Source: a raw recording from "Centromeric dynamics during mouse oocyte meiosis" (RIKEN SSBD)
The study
Time-lapse imaging of mouse oocytes in meiosis, covering SUMO, PIAS ligases, Sgo2 and PP2A at centromeres, and centromeric cohesion.

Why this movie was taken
It is one of several recordings of oocytes expressing tagged SUMO1, SUMO2 or SUMO3, apparently made to follow where each SUMO form is during meiosis. Here, going by the folder name, it is SUMO3 in its conjugatable (gg) form; "NG" in the file name may mean a NeonGreen tag, but this is not stated. Left panel: fluorescence, a maximum projection of 10 planes 2.7 µm apart. Green is tagged SUMO3; magenta is not named for this set and is probably H2B-mCherry (chromosomes). Right panel: transmitted light, middle plane only. 0.085 µm per pixel, field 30 µm. 64 frames about 10 min apart, 0 to 629.8 min; the stage at the first frame is not recorded and no treatment is mentioned. 36 frames are missing and black. Whole-field jumps are probably microscope re-centring. Images are smoothed, gamma 0.8, with fixed contrast per channel for this movie alone; bleaching is uncorrected, a weak channel may show mostly background, and projection hides depth.

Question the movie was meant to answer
Where is tagged SUMO3 in the oocyte relative to the chromosomes, and does its distribution or level change over the recording?

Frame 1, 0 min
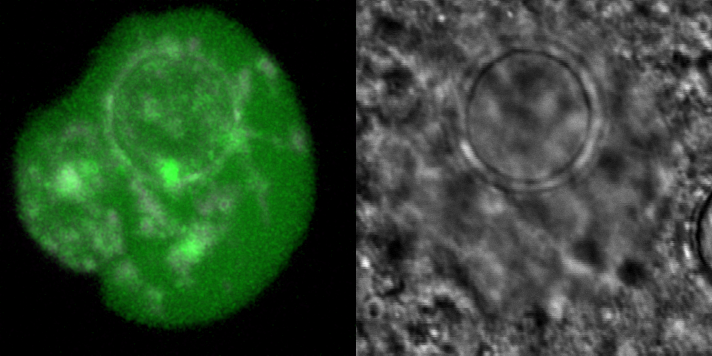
This mouse oocyte is still in prophase of meiosis I, with its nucleus, the germinal vesicle, intact. Tagged SUMO3 fills a nucleus about 25 µm across and is much weaker in the surrounding cytoplasm. The smooth sphere of about 11 µm in transmitted light is therefore the nucleolus, not the whole nucleus. Chromatin, probably reported by H2B, forms a rim around it, with further patches across the nucleoplasm. A complete rim marks the surrounded-nucleolus state of the most mature germinal vesicle oocytes [PMC9194678].

SUMO is attached to lysines through its C-terminal diglycine by E1, Ubc9 and E3 ligases such as PIAS, and is removed by SENP proteases. This conjugatable form can join that cycle, but its fluorescence cannot separate free from attached SUMO3. The nuclear pool is probably a mixture. SUMO3 is concentrated in a few foci, one beside the nucleolus and others over chromatin patches, possibly pericentromeric heterochromatin, where endogenous SUMO has been found in oocytes [PMC9194678], or nuclear bodies; overlap in projection does not prove contact.

The nuclear outline is notched and lobed, which could be normal shape or early deformation before breakdown. If meiosis resumes, envelope breakdown should release the soluble pool and expose any SUMO3 retained on condensing chromosomes and centromeres, where Sgo2-PP2A protects cohesin.

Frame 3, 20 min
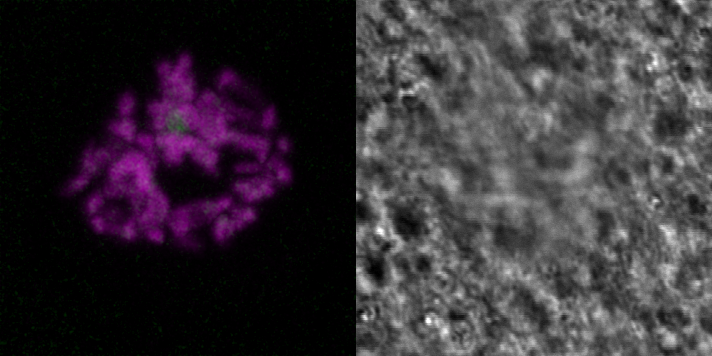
The oocyte has resumed meiosis and undergone germinal vesicle breakdown between 0 and 20 min. The nucleoplasmic SUMO3 signal has almost vanished, and neither the nuclear boundary nor the nucleolus is visible in transmitted light. In mouse oocytes, Cdk1-cyclin B drives this step by disassembling lamina, pores and nucleolus. Soluble SUMO3 has probably escaped into a cytoplasm tens of times larger than the nucleus, so dilution alone could explain most of the loss; desumoylation or degradation may add to it, but bleaching alone is unlikely to be this selective and abrupt.

The chromatin has condensed from a rim and patches into thick, crowded bodies about 18-19 µm across in total, probably bivalents clustered around gaps. A bound SUMO3 pool stays behind: it coats most of this chromatin weakly, well above the nearly empty cytoplasm, with one brighter focus over the mass. In other mouse oocytes, endogenous SUMO2/3 also gathers on chromatin after breakdown [PMC11496499]. Whether the focus is centromeric is unproven.

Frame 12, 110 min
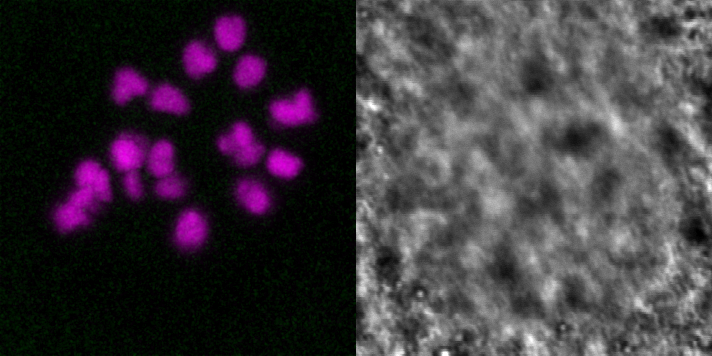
The oocyte has moved into prometaphase I: its crowded chromatin has resolved into about 16 separate compact bodies, most 2-3 µm across. Some are lobed or touching, so the count fits the 20 bivalents expected in mouse, with several overlapping. The brighter probable H2B signal agrees with denser chromatin, as condensin packs chromosomes under high Cdk1 activity. The bivalents are spread over about 22 µm, with no metaphase plate. Granular organelles lie mainly around a smoother central area, where a microtubule mass may be assembling, although microtubules are unlabelled.

SUMO3's focus has disappeared and its coat on chromatin has faded to at most a trace, with no visible centromeric spots. The pool retained at 20 min was therefore transient or is now near the detection limit. The diffuse signal around the bivalents is slightly higher than at 20 min, which fits release from chromatin, continued synthesis or both, though the difference is small enough for imaging offset to contribute. Desumoylation during condensation could explain the loss. Absence of visible SUMO3 does not rule out a small conjugated pool at centromeres.

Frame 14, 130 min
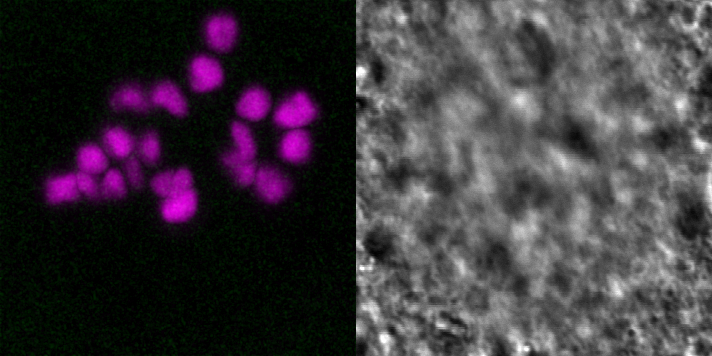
The oocyte remains in prometaphase I, and its bivalents are slowly rearranging, with no metaphase plate yet. Individual bivalents shift by roughly 1-3 µm relative to their neighbours over 20 min: one leaves the group at the far end, and several on one flank draw into a loose chain, while the set still spans about 23 µm. Motion in different directions points to local forces rather than drift of the whole cell. I now count about 18-20 bodies, some perhaps lobes of one bivalent, which fits 20 bivalents better than before.

The bivalents surround a chromatin-poor centre. In other mouse oocytes, microtubules from many acentriolar organising centres form a central ball, and chromosomes are pushed to its surface into a belt before stable kinetochore attachment. The same is probably beginning here, but projection could also create this gap.

Tagged SUMO3 shows no recovery on chromatin or at centromeres, so any pool there stays below detection.

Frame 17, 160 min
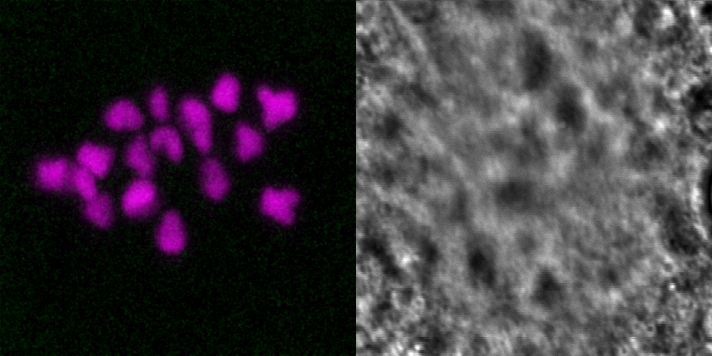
The oocyte is still in prometaphase I, but its bivalents are now being pulled and redistributed, probably as a spindle takes shape. They shift modestly in the first 10 min, then rearrange much more over the next 20: the touching groups mostly separate, and bodies now lie across the former chromatin-poor centre. The set still spans about 22 µm, without a plate.

Several compact bodies now look drop-shaped, bent or three-lobed. This fits kinetochore pulling resisted by chiasmata and arm cohesion, although a rotated bivalent or two overlapping ones could look similar. I count about 16 bodies, so some probably overlap. Faint straight striations cross the enlarged organelle-poor area in transmitted light, consistent with aligned microtubules, though these are unlabelled.

The filled centre weakens the earlier belt reading; the gap was temporary or depended on viewing angle, and the whole assembly may have turned.

Tagged SUMO3 remains at diffuse background, with no visible centromeric recruitment as bivalents change shape.

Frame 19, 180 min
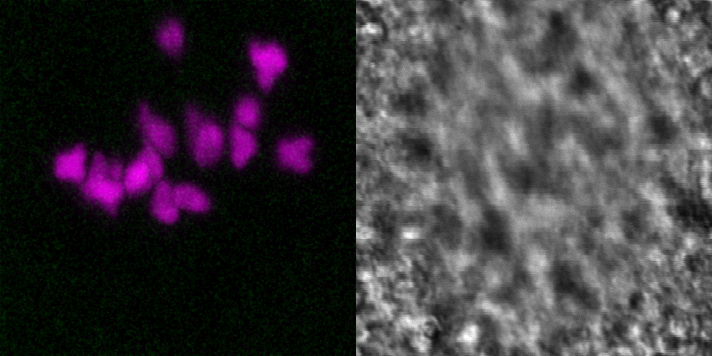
The oocyte is still in prometaphase I, but its bivalents now appear to be pulled along a shared axis, suggesting that the spindle is becoming bipolar. Several taper towards one side or the opposite side of the group, whereas at 160 min their orientations were more mixed. The striations in the organelle-poor area run at a moderate angle to these tips, consistent with a developing spindle axis. Opposing kinetochore pull resisted by chiasmata and arm cohesion would stretch bivalents this way, though overlap in projection can also create points.

Most bivalents have drawn into a loose, uneven band about 22 µm long across that axis, touching or overlapping more than before. At least one lies about 6 µm outside it, so congression is incomplete and there is no tight metaphase plate. Some movement may be whole-cell drift or turning, but the altered spacing shows local rearrangement.

Tagged SUMO3 shows no detectable enrichment on chromosomes or at the stretched tips, where centromeres might lie.

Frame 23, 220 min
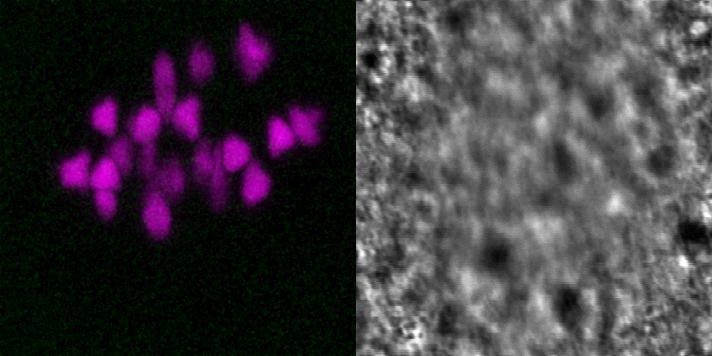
The oocyte is still in prometaphase I, and its bivalents are now under clearer tension along the spindle's probable long axis. Two or three have become narrow rods up to about 6 µm long and under 2 µm wide, lying nearly parallel, and many others are oval or tapered along the same direction. This strengthens the case for a bipolar spindle: opposing kinetochore pull probably stretches homologues that chiasmata and arm cohesion still hold together. The longest, dimmest rods could be two overlapping bivalents, but their shared alignment argues against overlap explaining them all.

The bivalents have also come apart sideways, so I now count about 19, close to the expected 20. They have not congressed, however: they occupy roughly 18 µm along the axis and 22 µm across it. The band at 180 min was therefore a passing arrangement or viewing effect, not the start of a stable plate. No homologues have visibly separated.

Tagged SUMO3 remains at background, even on the stretched bivalents.

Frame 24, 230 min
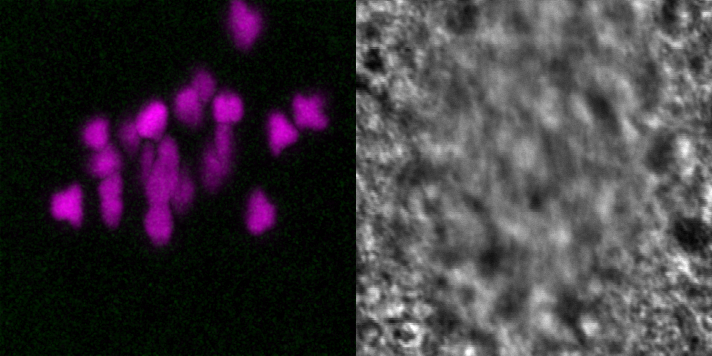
The oocyte is still in prometaphase I, with forces on its bivalents increasingly aligned but not yet balanced. Several bodies near the middle now lie as near-parallel rods, and the faint striations in the organelle-poor area run roughly the same way, so a bipolar spindle remains the best reading. The longest column, about 9 µm, is probably several bivalents overlapping or end to end rather than one stretched chromosome.

Positions along the axis are still unstable. The bivalents nearest one end have mostly moved in towards the group, while an outlier has shifted about 2.5 µm further out, leaving a gap of roughly 7 µm. Two on opposite flanks have moved about 2-3 µm the other way, so drift of the whole cell cannot explain this. Changing or incorrect kinetochore attachments, common in early mouse oocyte spindles, could produce such excursions. One flank body is cross-shaped, as a chiasma-linked bivalent can be, arguing against homologue separation there.

Tagged SUMO3 remains at background.

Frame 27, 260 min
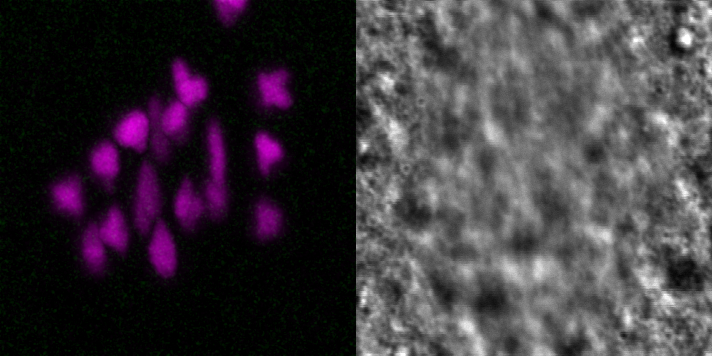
The oocyte is still in prometaphase I: spindle forces stretch many central bivalents, but the chromosomes are not held at a common midplane. By 240 min the central column had resolved into separate tapered bivalents, confirming overlap; about 19 bodies are then distinguishable. By 260 min one is a narrow spindle shape about 6 µm long. The nearby 8-9 µm rod has a swollen end and is probably two bivalents.

Excluding the outlier, the set now spans about 18 µm along the axis, up from 15 µm, so congression has not advanced. The outlier moved roughly 3 µm further out, then partly returned, while the flanks barely shifted. This suggests changing kinetochore attachments or motor pull rather than permanent loss. Flank bivalents stay compact, cross-shaped or three-lobed, perhaps because of weaker tension or a different viewing angle. The cross shape and tapered bodies still argue for linked homologues.

Tagged SUMO3 remains at background, even along stretched bivalents.

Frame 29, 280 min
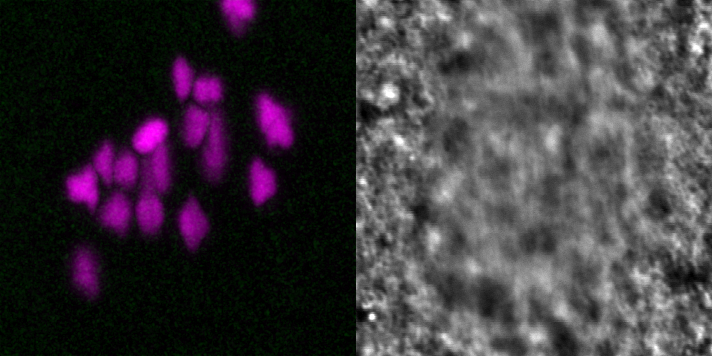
The oocyte is still in prometaphase I, and its bivalents are still being repositioned along the spindle's probable axis. On one flank, three separate bodies spread over about 11 µm have become two within about 5 µm. Their larger, faintly divided member probably contains two overlapping bivalents, so this flank seems to be drawing towards the middle. On the other side, one bivalent now lies alone, about 5 µm from its nearest neighbours. It probably moved outwards as they moved in, leaving outliers at both ends of the set and no plate.

The 8-9 µm rod is gone. A dim body about 6 µm long lies near its place, supporting the overlap reading, though shortening or tilting could contribute. A two-lobed body has split sideways across the axis, more like touching bivalents separating than homologues segregating. A diamond-shaped bivalent tapers towards both ends, consistent with balanced pull on linked homologues, although kinetochores are unlabelled.

Tagged SUMO3 remains at background.

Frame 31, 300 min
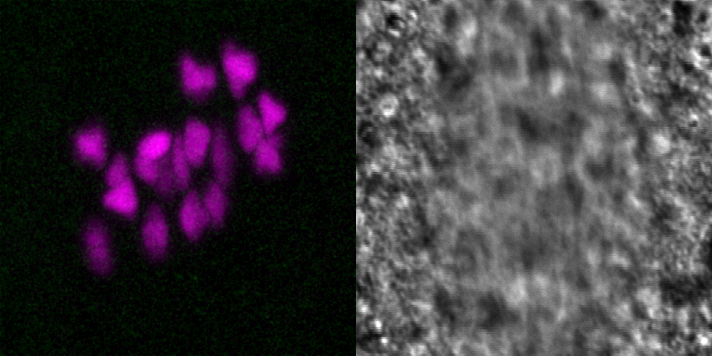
The oocyte is still in prometaphase I, but its spindle is now recovering outlying bivalents. The far outlier starts to move in between 280 and 290 min, by roughly 1.5-2 µm judged from its inner edge, then travels about 3.5 µm inwards in the next 10 min, ending about 3.5 µm from its nearest neighbour instead of 7. This supports the earlier view that it was never lost. Renewed kinetochore attachment or motor-driven sliding along microtubules could bring it in.

Over the whole 20 min, bivalents on both flanks move about 2-4 µm the opposite way, much of it before 290 min, so cell drift cannot explain the gathering. The whole set shortens from at least 25 to about 19 µm along the probable spindle axis. It forms an oblique band, not a tight plate. The diamond-shaped bivalent seems to swing outwards about 2 µm and return, so positions remain unstable.

An 8 µm rod at 290 min resolves into two bodies by 300 min, as does the divided flank body, again favouring overlapping bivalents over separating homologues. I count about 18. Tagged SUMO3 remains at background.

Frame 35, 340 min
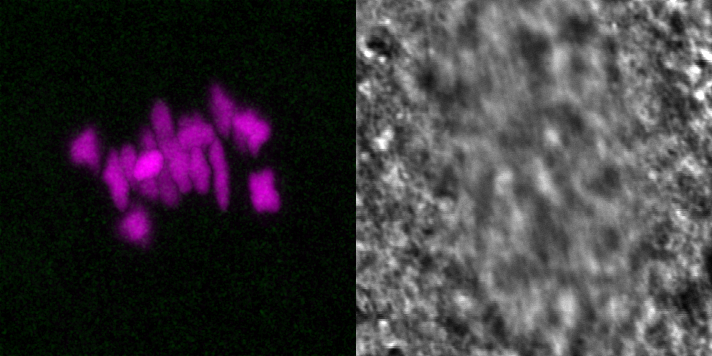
The oocyte has moved into late prometaphase I: most of its bivalents have congressed towards the spindle midzone, forming a loose plate. Between 300 and 340 min the set shortens from about 20 to 14 µm along the probable spindle axis while staying about 18 µm wide across it, so turning of the cell alone is an unlikely explanation. The gap in recording hides individual paths.

Most central bivalents are now slender, nearly parallel rods, one about 6 µm long and little over 1 µm wide, and faint striations run roughly alongside them. This suggests many homologous pairs are bi-oriented and stretched by opposing kinetochores, with chiasmata and arm cohesion resisting. In other mouse oocytes, kinetochore attachments stabilise gradually over hours as Cdk1 activity rises, which fits this timing, about 5.5 h after breakdown.

Congression is incomplete: compact bivalents remain at both flanks and one lies just poleward of the band. No homologues have visibly separated. Tagged SUMO3 remains at background, despite the probable tension.

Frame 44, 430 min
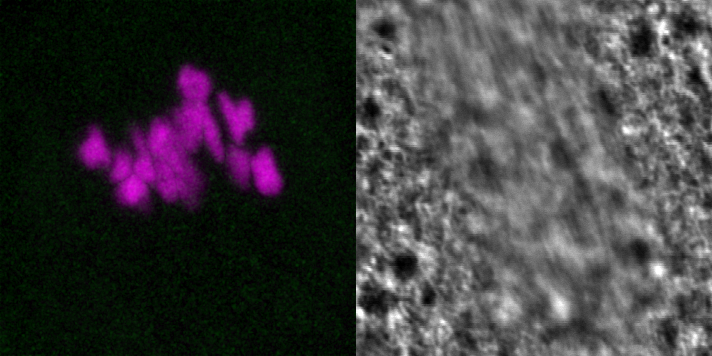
The oocyte is still in late prometaphase I, with a better-ordered spindle but no tight metaphase plate. Striations in the organelle-poor zone now run straight and parallel for much of its visible length, tilted roughly 10-15° from before. Several slender bivalents tilt the same way, suggesting that the spindle and chromosomes turned together as microtubule bundles matured, although focus may also sharpen the striations.

The bivalent lying poleward of the band at 340 min has apparently rejoined it by 370 min. By then a compact, two-lobed one projects on the opposite side, and it is still there at 430 min, so alignment remains unstable. The set extends about 13 µm along the striations, little tighter than before, although a tilted plate would also look thick in projection. Individual bivalents merge into a central mass, leaving about 14 distinguishable bodies; overlap is likelier than fusion.

No separated homologue sets are visible about 7 h after breakdown. In other oocytes, the spindle checkpoint and APC/C inhibition preserve cohesin at this stage. Diffuse SUMO3 has risen by about half since 340 min, while the chromatin marker on the chromosomes is no brighter, so a general gain in detection is unlikely; continued synthesis of the tagged protein or release from conjugates could supply it. The chromosomes carry at most a trace above this background, without centromeric spots.

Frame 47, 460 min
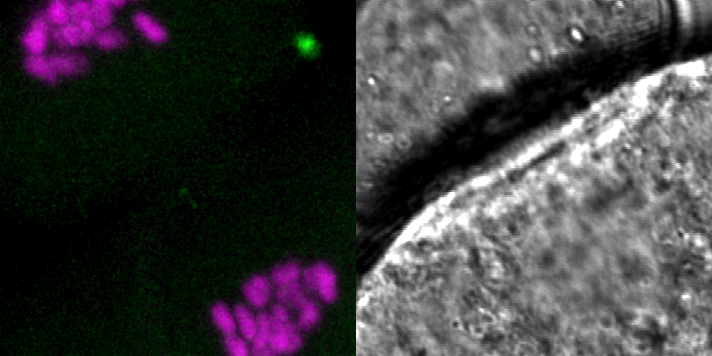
The oocyte has completed homologue segregation and largely finished first polar body formation within 30 min. Two chromosome sets now lie about 29 µm apart, on either side of a sharp cell boundary. APC/C has presumably destroyed securin and cyclin B, so separase cut arm cohesin and resolved the chiasmata, while Sgo2-PP2A should have spared centromeric cohesin to keep sisters paired. Anaphase itself was not captured, so the loose plate at 430 min was probably closer to metaphase than I judged. Both sets are cropped, so equal segregation cannot be checked. One body sits apart from the set on the polar-body side, but need not be missegregated.

Tagged SUMO3 appears as two faint foci about 1.5 µm apart, between the sets and aligned with their axis. This suggests the two flanks of the forming midbody, where PRC1 forms paired discs in mouse oocytes [PMC10654508]. In two other oocytes recorded with the same SUMO3 construct, SUMO3 also appears between the separating sets at this stage. A much brighter focus near the cell boundary, away from both sets, may be an aggregate or extracellular material. Chromosomes and centromeres remain without visible enrichment.

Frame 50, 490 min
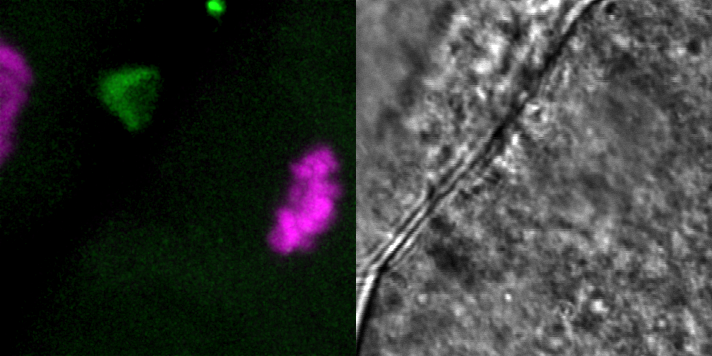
The oocyte has gathered its chromosomes for meiosis II without forming a nucleus, and tagged SUMO3 has returned to them. The separate bodies at 460 min have merged into a dense mass about 10 by 4-5 µm, lying nearly parallel to the polar body boundary. Mouse oocytes normally go straight from meiosis I to II as Cdk1 activity recovers. This may be late telophase clustering or an early metaphase II plate seen edge-on; the spindle is unlabelled. SUMO3 coats this mass weakly but clearly above the cytoplasm. Equally bright bivalents in meiosis I showed no such signal, so spill-over from the chromatin marker cannot explain it. A dip in Cdk1 activity between the divisions could let SUMO be conjugated to chromatin again. The visible, cropped edge of the polar body chromatin is smoother and dimmer, without detectable SUMO3.

SUMO3 also fills a triangular body about 5 by 3.5 µm, brighter along its edges, on the polar body side of the boundary and without detectable chromatin. Its place between the two chromosome sets, where the faint foci lay at 460 min, makes midbody material the best reading; other SUMO3-expressing oocytes form the same body from a midzone band. Which proteins carry the SUMO3 is unknown. A bright focus remains near the boundary, probably the earlier one.

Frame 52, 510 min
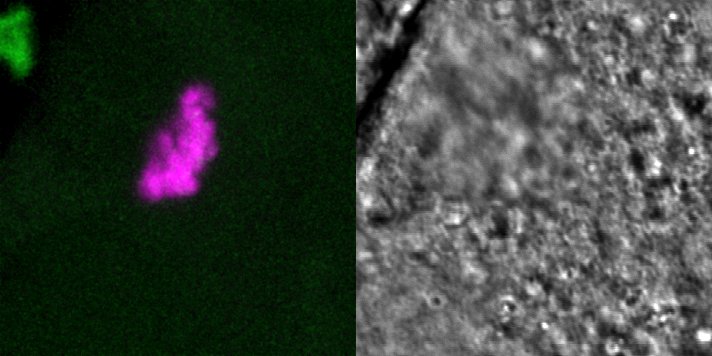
The oocyte is holding its chromosomes condensed and clustered, consistent with entry into meiosis II without an interphase nucleus, and they remain coated with tagged SUMO3. The compact mass has lasted 20 min, still about 10-11 µm long and 4-5 µm wide, with its long axis little changed. One end is now broader and a side lobe stands out, suggesting modest chromosome rearrangement rather than decondensation. SUMO3 follows the densest chromatin, with a few brighter spots that could be centromeric but cannot be assigned without a marker. An organelle-poor zone reaches from these chromosomes towards the polar body boundary, about 14 µm away; it may hold assembling or leftover spindle microtubules, but I see no clear striations. A metaphase II plate is still unproven.

The SUMO3 body by the boundary has brightened and filled in more evenly. Its position relative to the chromosomes has changed little, so the large shared displacement is probably re-centring. SUMO3 is probably accumulating there, although depth could contribute and cropping prevents measuring the total. Its persistence fits a midbody remnant better than a passing midzone structure. Diffuse SUMO3 in the cytoplasm keeps rising. The polar body chromatin and the separate bright focus are out of view.

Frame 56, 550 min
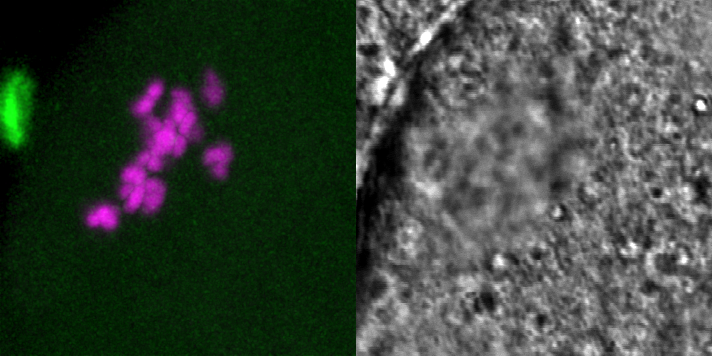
The oocyte has entered prometaphase II: its clustered chromosomes come apart individually without passing through an interphase nucleus. By 540 min the mass had drawn out into a bar about 12 µm long and 2-3 µm wide, with a few bodies beyond one end. By 550 min it had loosened into a 17 µm band with outliers on both sides. The bar was therefore not a stable metaphase II plate; spindle assembly is probably pulling the chromosomes apart, though turning may exaggerate the change. Several bodies show two parallel lobes, as expected of sister chromatids joined by protected centromeric cohesin. Scatter without two opposed sets argues against anaphase II.

The chromosomes also lie about 4 µm nearer the polar body boundary, perhaps through actin-driven cortical positioning.

Tagged SUMO3 still marks the bar at 540 min, but by 550 min it has faded almost into the rising cytoplasmic signal, leaving one small bright spot. Desumoylation as Cdk1 activity climbs would fit this, although loosening also removes overlapping chromosomes that add to the signal. The SUMO3 body at the boundary is brighter than at 510 min and about 7 µm long, especially bright along one edge; the field edge cuts it, so its width and total are unknown. Further accumulation on midbody material is likeliest.

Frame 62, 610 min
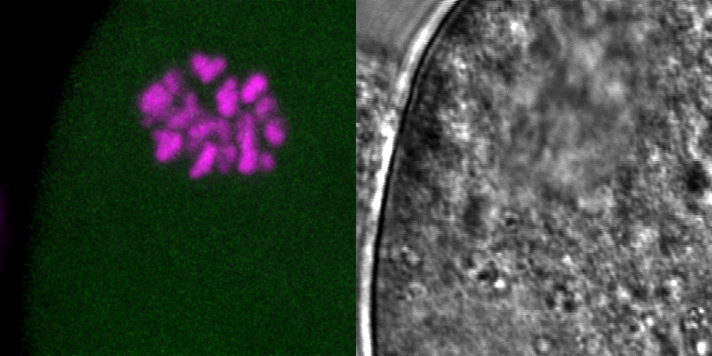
The oocyte is still in meiosis II, with condensed chromosomes regrouped around a shared centre and no sign of anaphase II. The 17 µm band and its outliers have become a rounded cluster about 12 by 10 µm, with some 17 distinguishable bodies. Several are short rods or two-lobed, consistent with paired sisters. Kinetochore-microtubule forces may be congressing them, with this being a plate viewed nearly face-on. Equally, the spindle may simply have turned while chromosomes remain in prometaphase II; the 60 min gap hides the path, and no spindle axis is visible.

The cluster centre lies about 12-13 µm from the oocyte surface, slightly farther than at 550 min, which does not support my earlier suggestion of sustained cortical approach.

The SUMO3 body is no longer visible. A patch of chromatin, probably the polar body's, is just visible at the field edge beyond the oocyte surface, in a different direction from the chromosomes than at 490 min. The oocyte has therefore turned or the polar body has slid, and probably carried the SUMO3 body out of view; dispersal is less likely, as a similar body stayed bright for at least 90 min in another oocyte. SUMO3 in the cytoplasm has risen further, and the chromosomes show no detectable enrichment above it.

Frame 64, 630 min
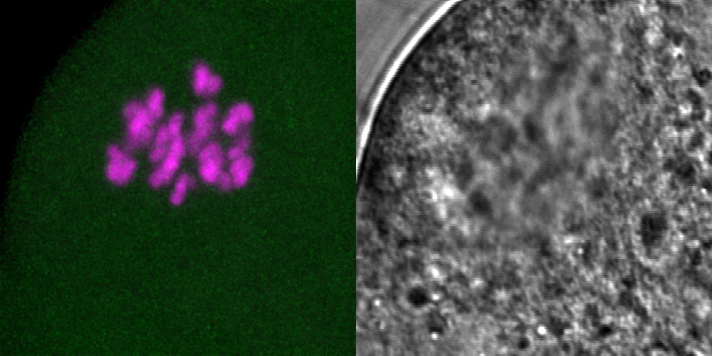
The oocyte ends the recording still in meiosis II, probably in prometaphase, with condensed chromosomes being repositioned but not yet aligned. The cluster changes little in extent by 620 min, then loosens to about 12.5 by 12 µm. Chromosomes at opposite ends move about 1.5 µm further apart and several rods lie nearly parallel, suggesting kinetochore pull along a developing spindle axis. The longest, about 6 µm, is probably several chromosomes overlapping. This weakens the face-on plate reading at 610 min, although turning could contribute. With no two opposed sets, there is no sign that sisters have lost centromeric cohesion. The cluster centre stays about 12-13 µm from the oocyte surface, so the visible shift is mostly whole-cell movement.

Tagged SUMO3 is diffuse and at its brightest cytoplasmic level since breakdown, with no detectable chromosomal or centromeric enrichment above it. Overall, the strong nuclear pool was lost at germinal vesicle breakdown, a bound coat faded during condensation, and SUMO3 returned to the oocyte's chromosomes only briefly and weakly between the divisions, while a much brighter body built up near the polar body boundary. A small conjugated pool at centromeres could still lie below detection.

